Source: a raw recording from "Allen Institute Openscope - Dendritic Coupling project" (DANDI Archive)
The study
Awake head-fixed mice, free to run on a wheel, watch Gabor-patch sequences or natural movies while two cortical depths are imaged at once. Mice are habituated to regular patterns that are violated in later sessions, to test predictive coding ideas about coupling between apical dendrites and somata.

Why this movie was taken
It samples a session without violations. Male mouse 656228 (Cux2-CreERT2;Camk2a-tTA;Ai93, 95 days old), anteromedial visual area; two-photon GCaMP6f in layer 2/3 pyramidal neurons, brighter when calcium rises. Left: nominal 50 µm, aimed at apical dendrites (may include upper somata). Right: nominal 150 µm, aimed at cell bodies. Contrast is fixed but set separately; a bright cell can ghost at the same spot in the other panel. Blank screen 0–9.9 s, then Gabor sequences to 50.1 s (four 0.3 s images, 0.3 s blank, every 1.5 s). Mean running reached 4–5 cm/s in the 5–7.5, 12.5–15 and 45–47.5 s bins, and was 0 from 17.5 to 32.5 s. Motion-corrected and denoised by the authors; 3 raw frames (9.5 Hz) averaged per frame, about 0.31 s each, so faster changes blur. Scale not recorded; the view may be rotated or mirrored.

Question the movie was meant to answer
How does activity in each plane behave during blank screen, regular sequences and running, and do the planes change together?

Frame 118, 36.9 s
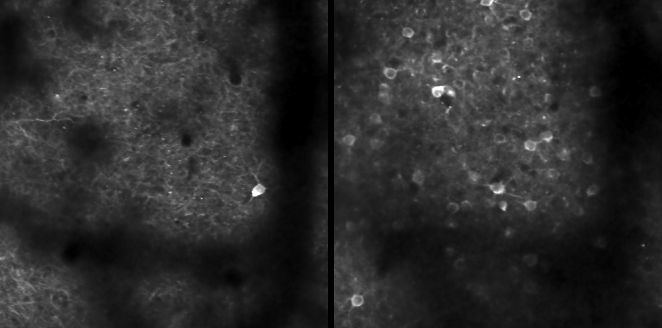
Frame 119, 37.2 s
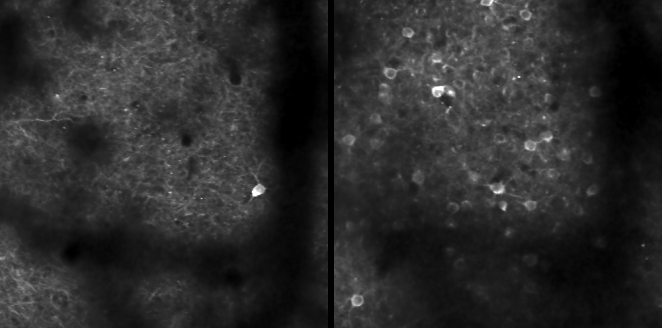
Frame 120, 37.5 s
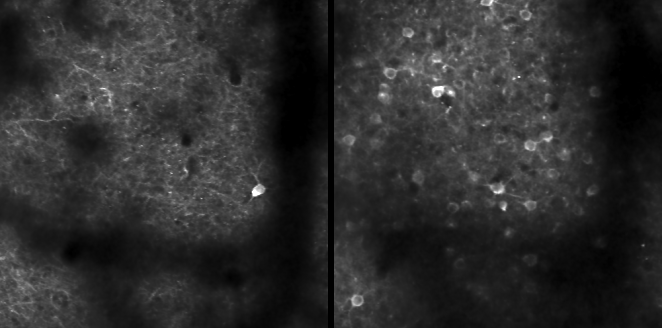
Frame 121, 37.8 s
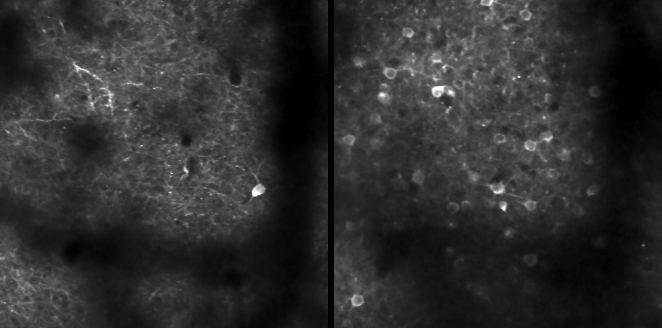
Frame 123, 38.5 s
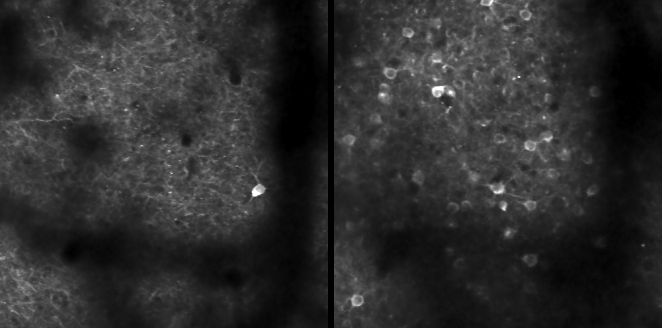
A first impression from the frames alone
A whole tuft fires once at rest, with candidate parts of the same cell active below. Seen: several branches and a beaded stretch rise together at 37.5-37.8 s and fade together by 38.5 s, while fine processes under the base, running in other directions, and a very dim soma follow the same time course. The brighter stacked soma fires again at 48.2-48.9 s with the tuft silent. Known: dendritic or back-propagating spikes can load whole tufts. Inference: the processes or the dim soma could belong to the tuft's cell, making this the best soma-tuft candidate in the movie; shared network drive is equally able to explain it. It occurs at rest and is not repeated at the same stimulus phase at 39.1 s.

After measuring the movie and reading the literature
A dendritic tree lights up during a group burst
Once in a 50-second clip, in a resting mouse, branches that look like one cell's upper tree lit up together while 10 of 68 active spots in the deeper layer also switched on; one dim cell body below might own those branches, but this is unproven.

What is untested comes first. There is no z-stack, no traced trunk and no un-denoised or full-session trace here, so which soma owns the tuft, and what kind of spike loaded it, cannot be decided.

The event itself is real, and there is one of it. In the 50 µm plane a branching dendrite rises from frame 120, peaks at 121 (dF/F 0.69-1.24) and is mostly gone by 123, with no drift or repeated frame. Fine processes and a dim soma in the 150 µm plane peak with it, although one process spot leads by a frame. They are not ghosts: sharp bleed between planes is a few per cent, and the dim soma has no counterpart above.

The first reader missed the context. This is the most synchronous moment of the clip: onsets at 34 of 242 upper spots and 10 of 68 lower spots in a one-second window. A remote dendrite follows the same course (r=0.94). Coincidence in that window says little about ownership.

Other moments say a little more. The stacked soma is out: it peaks late and fires alone at frame 155. The dim soma has the best waveform of eight responders (0.963), and near frame 140 it brightens weakly with the tuft base. So the tuft did not fire strictly once. But a distant burst soma also shares that bump, and a tuft bump at 136 has no soma partner.

Processing limits this further. Around 150 other isolated events in six movies the traces carry a pedestal of about ten to twelve frames each side, best read as denoiser spread (inference). It accounts for the low shoulders, and it inflated my first estimate of coupling outside the event (0.85). With event and pedestal removed, the dim soma still ranks first of 109 spots (r=0.44, none of 80 displaced masks as good), but before the burst there is no relation (r=0.04, rank 46), and in frames 133-138 it is negative (-0.70). In two other movies of this field, neither structure fires strongly; correlations are -0.04 and 0.27.

I commit to one global event in one layer 2/3 tuft during a shared burst (about 75%). The dim soma as parent is about 40% likely, slightly behind shared drive. A stimulus role is weak, but both the large and small events fall at the same phase of 26 cycles.

No paper for this dataset was found, and the earlier project could not pair somata with dendrites. The nearest opened result already reports, in traced layer 2/3 cells, that most dendritic transients are global. What is left is an untraced candidate pair in area AM.

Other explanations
1. Shared network drive, dim soma and tuft from different cells: about 45%. FOR: largest burst of the clip in both planes; a remote dendrite at (184,172) follows the tuft with r=0.94; a distant soma (166,141) also shares both weak bumps. AGAINST: the remote dendrite does not join frame 140 (0.01), and the dim soma outranks 108 other spots once the event is removed.
2. The processes beneath the base are the tuft's trunk or obliques: about 25%. FOR: directly under the base and too bright for the measured crosstalk. AGAINST: other directions; one spot peaks a frame early; bumps of 0.004, 0.000 and 0.041 at frames 130, 136 and 140.
3. Stacked soma (49,97) is the parent: below 5%. It fires alone at 155 and peaks one frame late.
4. Local tuft spike without somatic firing: about 10%; not excludable without a traced soma.
5. Processing artefact. Motion, repeated frames or crosstalk as cause of the fast peak: below 2%. Averaging 3 raw frames cannot create the branches but blurs order and could make separate cells look simultaneous. Denoising produces the low shoulders (inference) and could sharpen or blend weak structures, so the frame-140 event is less secure than frame 121. The excerpt is 480 of 37455 raw frames, so "once" says little about rate. The two planes are separate panels, not a projection.
6. Stimulus response: weak but not closed. Of 26 cycles at this phase one gave 0.82 and the next best 0.18. That second cycle is the frame-140 event, which falls at the same phase (about 0.9 s; arithmetic from the frame times), so a rare response to one image is possible with 2 of 26.
Several are compatible, so percentages do not sum to 100.

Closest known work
NEAREST: PMC6821494 (Kerlin 2019), opened at passages: soma and dendrites of traced layer 2/3 and layer 5 cells, GCaMP6f from Ai93, motor cortex; most dendritic transients coincide with global events, likely mediated largely by back-propagating spikes in layer 2/3, and isolated events are rare. Same: multi-branch global event, layer 2/3, same reporter. Differs: traced cells, task, area. Left as new: only an untraced example in area AM under regular Gabor sequences.
PMC6974354 (Francioni 2019), opened at passages: tuft-wide, highly correlated transients in V1 layer 5, sibling branches r=0.92, correlation unchanged by locomotion. Same: whole-tuft events, also when stationary. Differs: layer 5, V1.
PMC7001879, opened at passages: tuft-wide events in barrel cortex layer 1, with layer 2/3 also imaged; back-propagation not excluded. Differs: reward task.
PMC10860604, opened at passages: layer 2/3 Cux2 tufts and somata with Gabor sequences, not from the same neurons.
PMC9233502, opened at passages: layer 2/3 tuft and basal dendrites, anaesthetised auditory cortex.
PMC10192216, not opened: dataset descriptor of the earlier project.

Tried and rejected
Crosstalk as source of the lower-plane signal. Shoulders as real paired activity: a first test gave r=0.85 outside the event, but its filter ran across the event and the pedestal extends about 10-12 frames; cutting out frames 109-132 first lowered it to 0.44, and to 0.04 for frames 1-108, so the 0.85 and the high pre-event values of a check are discarded. In the same a check frames 1-100 gave 0.06, which already spoke against it. The claim that the dim soma alone among burst somata joins frame 140 was dropped: (166,141) does too. Same tuft on other days: no strong event. Reliable response at a fixed stimulus phase: absent. A search for a paper documenting the denoiser pedestal did not return one; the link to the denoiser is inference.

